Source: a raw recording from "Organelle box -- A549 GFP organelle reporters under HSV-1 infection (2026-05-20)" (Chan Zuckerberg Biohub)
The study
Live A549 human lung adenocarcinoma cells, each well carrying one of eight GFP-tagged organelle markers, are filmed uninfected or with mCherry-tagged herpes simplex virus 1 (HSV-1) at MOI 3, on a spinning-disk confocal.

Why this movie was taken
It is one of 14 fields from infected well C4 carrying GFP-tagged EEA1, a marker for early endosomes; nine fields of well D4 are the uninfected control. Nobody chose it for what it shows. Four panels of one field: top left, EEA1 GFP (maximum projection, which may not span the cells' whole depth); top right, label-free phase, one plane; bottom left, the virus's mCherry, which fills infected cells, one plane; bottom right, Hoechst (DNA), one plane. Only 3 frames, at 0, 3 and 6 h after virus was added; cells can move, divide or detach unseen between them. Later frames had no cells in focus and were cut. 0.349 µm per pixel. Fluorescence is shown at gamma 0.7 with fixed contrast; the brightest parts can saturate. Bleaching, drift and focus are not corrected. Fields of one well may overlap and are not independent replicates.

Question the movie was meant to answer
Do the EEA1 signal, cell shape, nuclei and viral mCherry change over the first 6 h after virus is added, and if so, how and in which cells?

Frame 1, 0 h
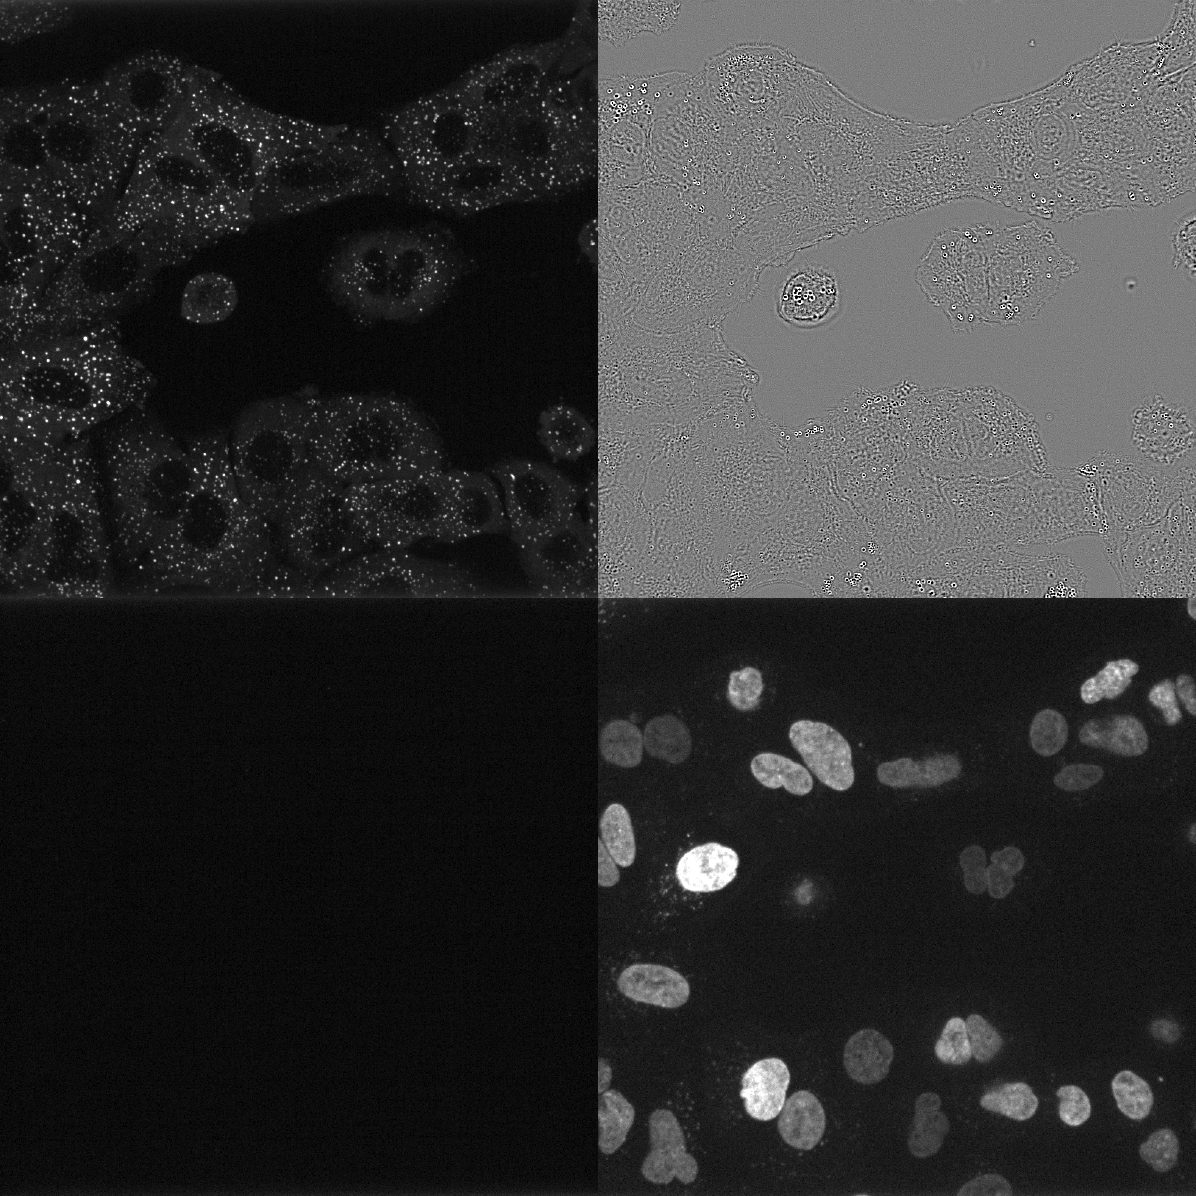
A549 cells, a line derived from human lung epithelium, are growing as flat, joined sheets with bare substrate between them. EEA1 is a tether on early endosomes, the first sorting stations for internalised cargo: it binds active Rab5 and the lipid PI3P, and helps incoming vesicles dock and fuse. HSV-1 can enter cells by fusing at the surface or after endocytosis, depending on cell type. Its capsid then travels to the nucleus, where viral genes are expressed. At MOI 3, about 95% of cells should receive at least one infectious particle if virus spreads randomly. The experiment asks whether endosomes, cell shape and nuclei change as the viral programme starts.

At 0 h the cells look uninfected: mCherry is at background everywhere, as expected before viral genes can be expressed, though this cannot tell us whether particles have bound. EEA1 marks many separate puncta scattered through the cytoplasm over a dim, probably cytosolic pool, with dark nuclei, and puncta vary in number and brightness between cells. Most cells are well spread and the sheets cover about 70% of the field. One isolated cell and two at the field's edge are already compact or rounded, so rounding alone cannot later be credited to virus. Away from the sheets, two cells lie pressed together with a boundary between them, their lobed nuclei side by side; they may be sisters. Hoechst intensity also differs widely, probably through uneven dye uptake, DNA content or focal height.

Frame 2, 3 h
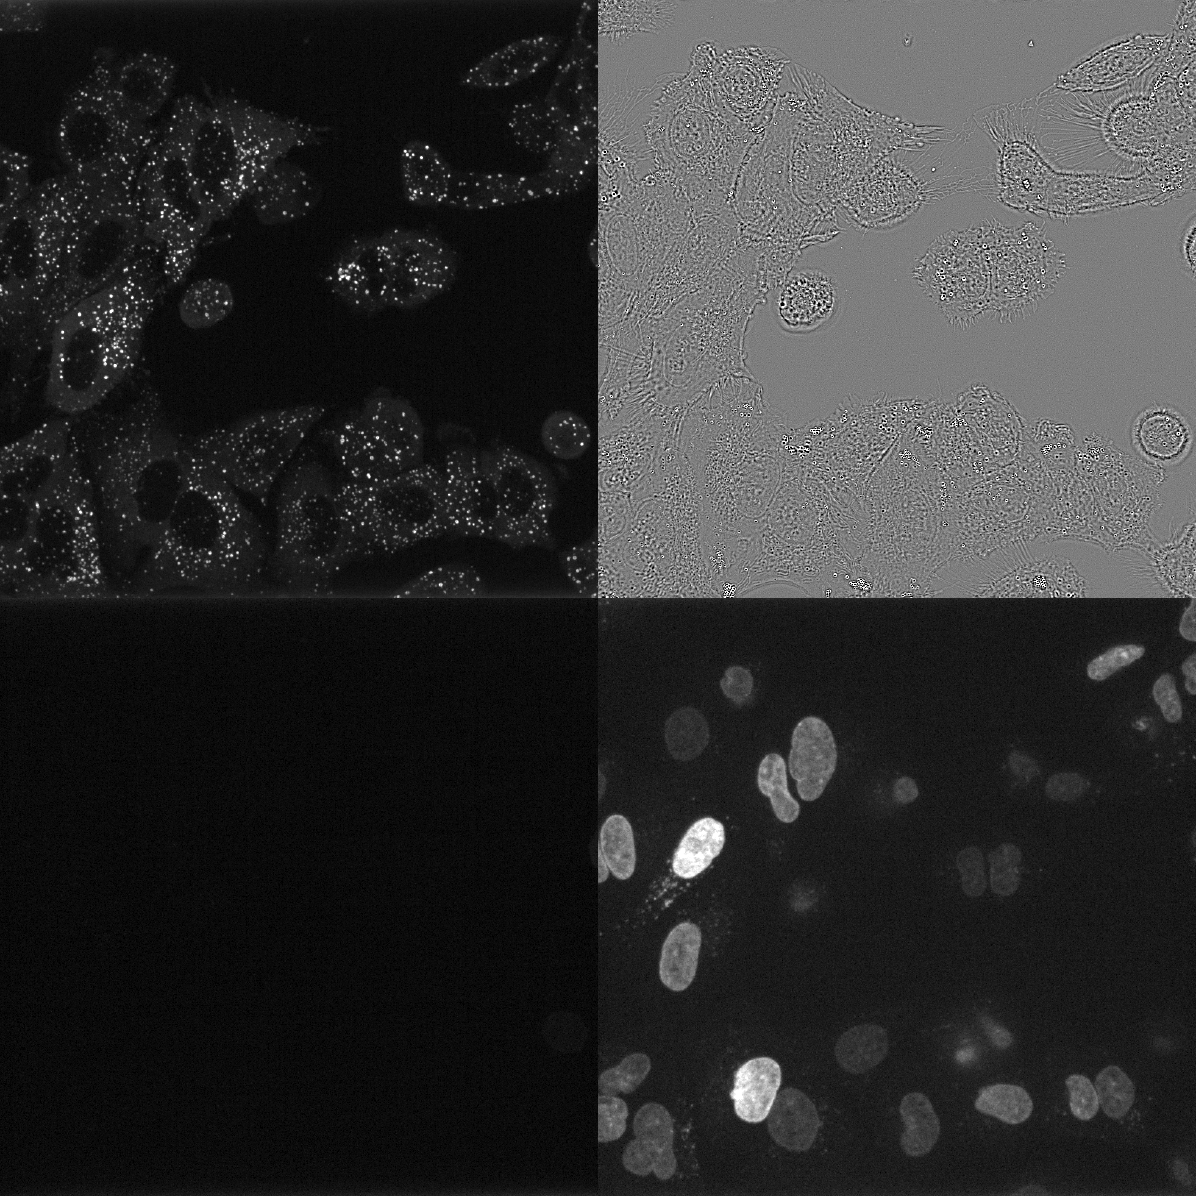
The epithelial sheet is loosening as its cells contract. The bridge joining the upper groups has withdrawn, leaving a wide gap, and the new edges trail thin threads, probably retraction fibres still attached to the substrate. Cells now cover about 65% of the field, down from 69%, whereas in three uninfected fields coverage rose by 2 to 4 points over the same interval. Ordinary motility or imaging light is therefore a poor explanation, though one well per condition cannot exclude a difference between wells. Some nuclei near the lower sheet's edge are now blurred, as expected if their cells have thickened and lifted.

Viral expression is only just detectable, in two cells at the field's edge that were compact at 0 h and are now smoothly round. The contracting cells show none, so they may be responding to virus before the reporter is visible.

EEA1 puncta are fewer per cell area (roughly a fifth down) but brighter, and crowd beside some nuclei and at the outer end of one cell of the abutting pair. Uninfected fields hold puncta number and brightness nearly constant. In other cells, early endosomes gather beside the nucleus as HSV-1 infection proceeds (PMC7948757); contraction, or fusion into fewer, larger endosomes, could also do this. The fully visible mCherry-positive cell and the isolated round cell both keep discrete puncta. Many nuclei are dimmer in Hoechst, but uninfected nuclei also lose about a fifth to a quarter, so bleaching or dye loss probably explains part of it.

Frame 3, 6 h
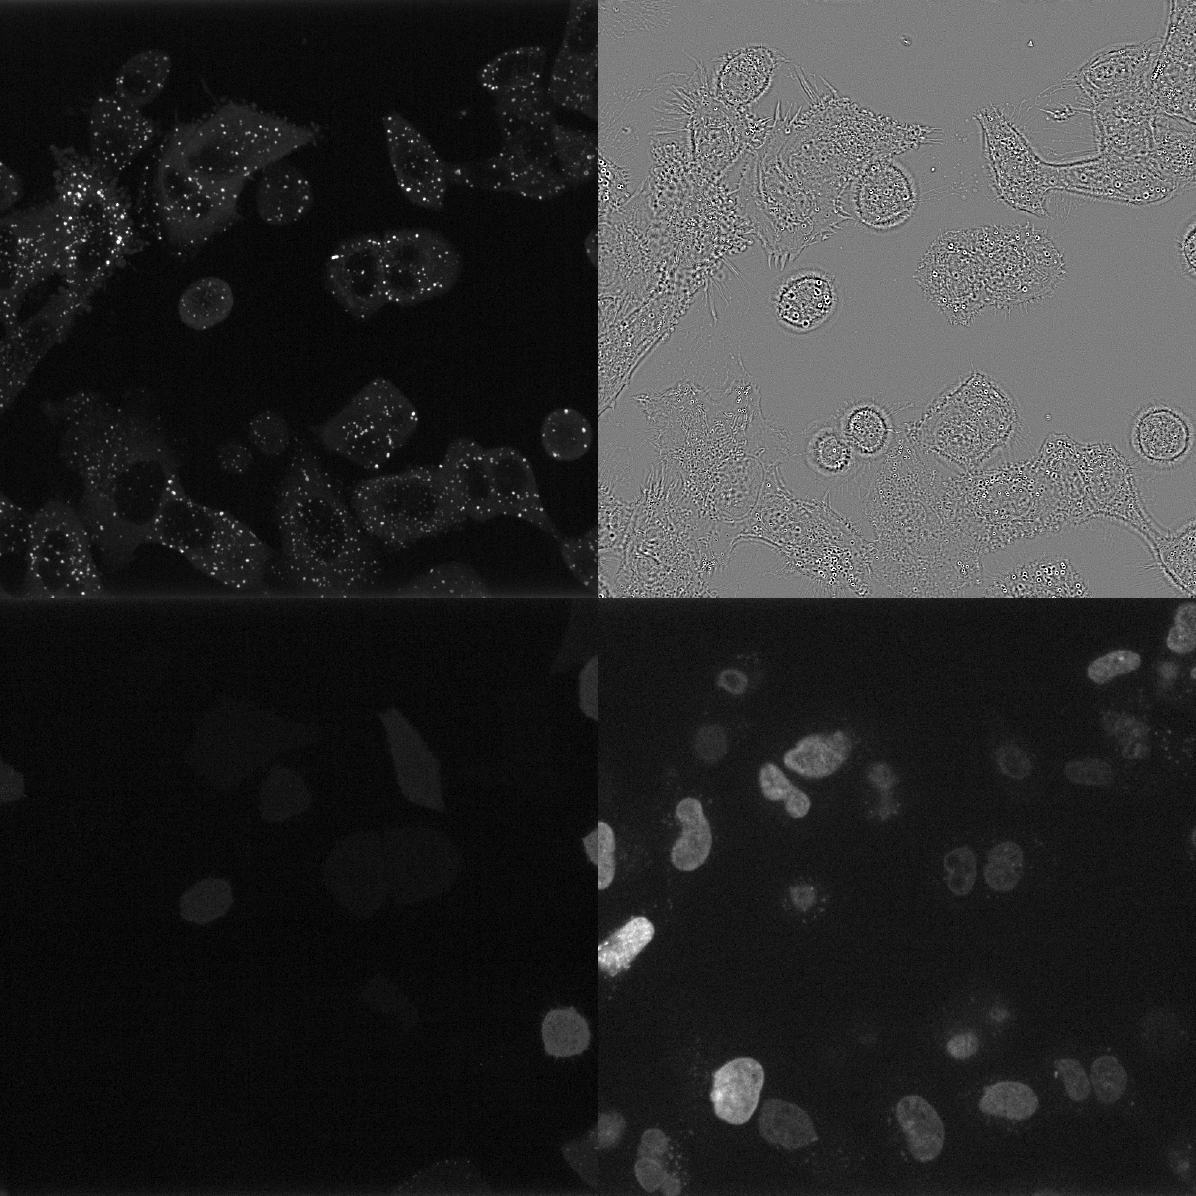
Viral gene expression is now visible in about fourteen cells, at very uneven levels, with a few more barely above background. The two edge cells that led at 3 h are by far the brightest; the isolated round cell and a spindle-shaped one are intermediate, and both cells of the abutting pair are faint and nearly equal. Expression is therefore staggered, as in other HSV-1 time-lapse work, where onset differed by more than 3 h between cells even at MOI 5 (PMC5671993).

The sheets have broken up further, and coverage has fallen to about 54% while uninfected fields held or gained ground. The contracted upper cell now shows faint mCherry, and the cell that had withdrawn from the bridge has rounded beside it and is also positive, so retraction preceded detectable reporter in both. However, many retracting cells remain negative, as do two small round bodies newly beside the lower sheet, where a spread cell lay at 3 h: rounded cells, or a divided or fragmenting one.

EEA1 puncta per cell area are down by about a third from 0 h, against 3 to 7% in uninfected fields. In the contracted upper cell they roughly halved since 3 h, but negative lower cells lost them too, and positive and negative areas now have similar densities, so endosome loss does not track mCherry. Hoechst is hollowed in the spindle cell's nucleus, in one nucleus of the pair, and in a rounded upper cell with barely detectable mCherry. Viral replication compartments can displace chromatin this way (PMC6832731), but focus or nuclear shape could contribute.

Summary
EEA1 helps build early endosomes by tethering incoming vesicles so they can fuse. HSV-1 must deliver its genome to the nucleus before viral genes, and here mCherry, can be expressed. At 0 h A549 cells formed mostly flat, joined sheets with scattered EEA1 puncta and no visible mCherry. By 3 h the sheets had retracted, leaving probable retraction fibres, and puncta were fewer but brighter, clustered beside some nuclei. Only two compact edge cells were mCherry-positive. By 6 h about fourteen cells expressed mCherry at very uneven levels, more cells were rounded or separated, and puncta had thinned in positive and negative cells alike. Cell coverage fell from about 69 to 65 to 54%, and puncta per cell area by about a third. Some nuclei showed hollowed Hoechst, including one of two abutting cells. In three uninfected fields coverage rose and puncta density fell by only 3 to 7%. Together these changes fit a staggered infection in which contraction and endosome rearrangement begin before the reporter is detectable. With one well per condition the link to virus is strong but not proved, and at three-hour intervals the identity of moving cells is partly inferred.

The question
Yes, all four change. Viral mCherry clearly rises, from none at 0 h to two cells at 3 h and about fourteen at 6 h. Cells retract and round at 3 and 6 h, whether mCherry-positive or negative; two other infected fields lost coverage likewise (73 to 54-55%), and uninfected fields did not. EEA1 puncta become fewer and brighter at 3 h and sparser at 6 h, unlike uninfected fields, but this does not follow mCherry cell by cell. Cell height and incomplete projection could contribute. Nuclei move and many dim; uninfected nuclei also lose roughly a fifth to a third of their Hoechst, so part of the dimming is not viral, and lost focus adds more. A few nuclei look hollowed at 6 h, all in cells with at least trace mCherry, but they are too few to settle. These comparisons favour an effect of infection on shape and EEA1. They cannot separate virus from other differences between two wells, including the denser uninfected sheets at 0 h.

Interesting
First, the upper cell and the bridging cell retract by 3 h but show mCherry only at 6 h. Incoming virion proteins or early viral genes might loosen adhesion before the reporter is visible. The order is fairly secure and uninfected sheets did not retract, but the mechanism is unknown. Compare UV-inactivated virus with frames every few minutes, labelling focal adhesions.

Second, the two edge cells that lit up first and brightest were compact at 0 h, and the isolated round cell was also among the brighter ones at 6 h. Compact cells may permit faster expression, or simply put more cytoplasm into one optical plane. Confidence is low, with three cells. Measure mCherry through full z-stacks against starting shape in many fields.

Third, the two abutting cells have nearly equal mCherry at 6 h, yet one nucleus is hollowed and the other much less so. Reporter level may not reveal how far nuclear replication has advanced. Confidence is low, as focus could differ. Stain ICP8 and viral DNA in z-stacks of cells matched for mCherry.

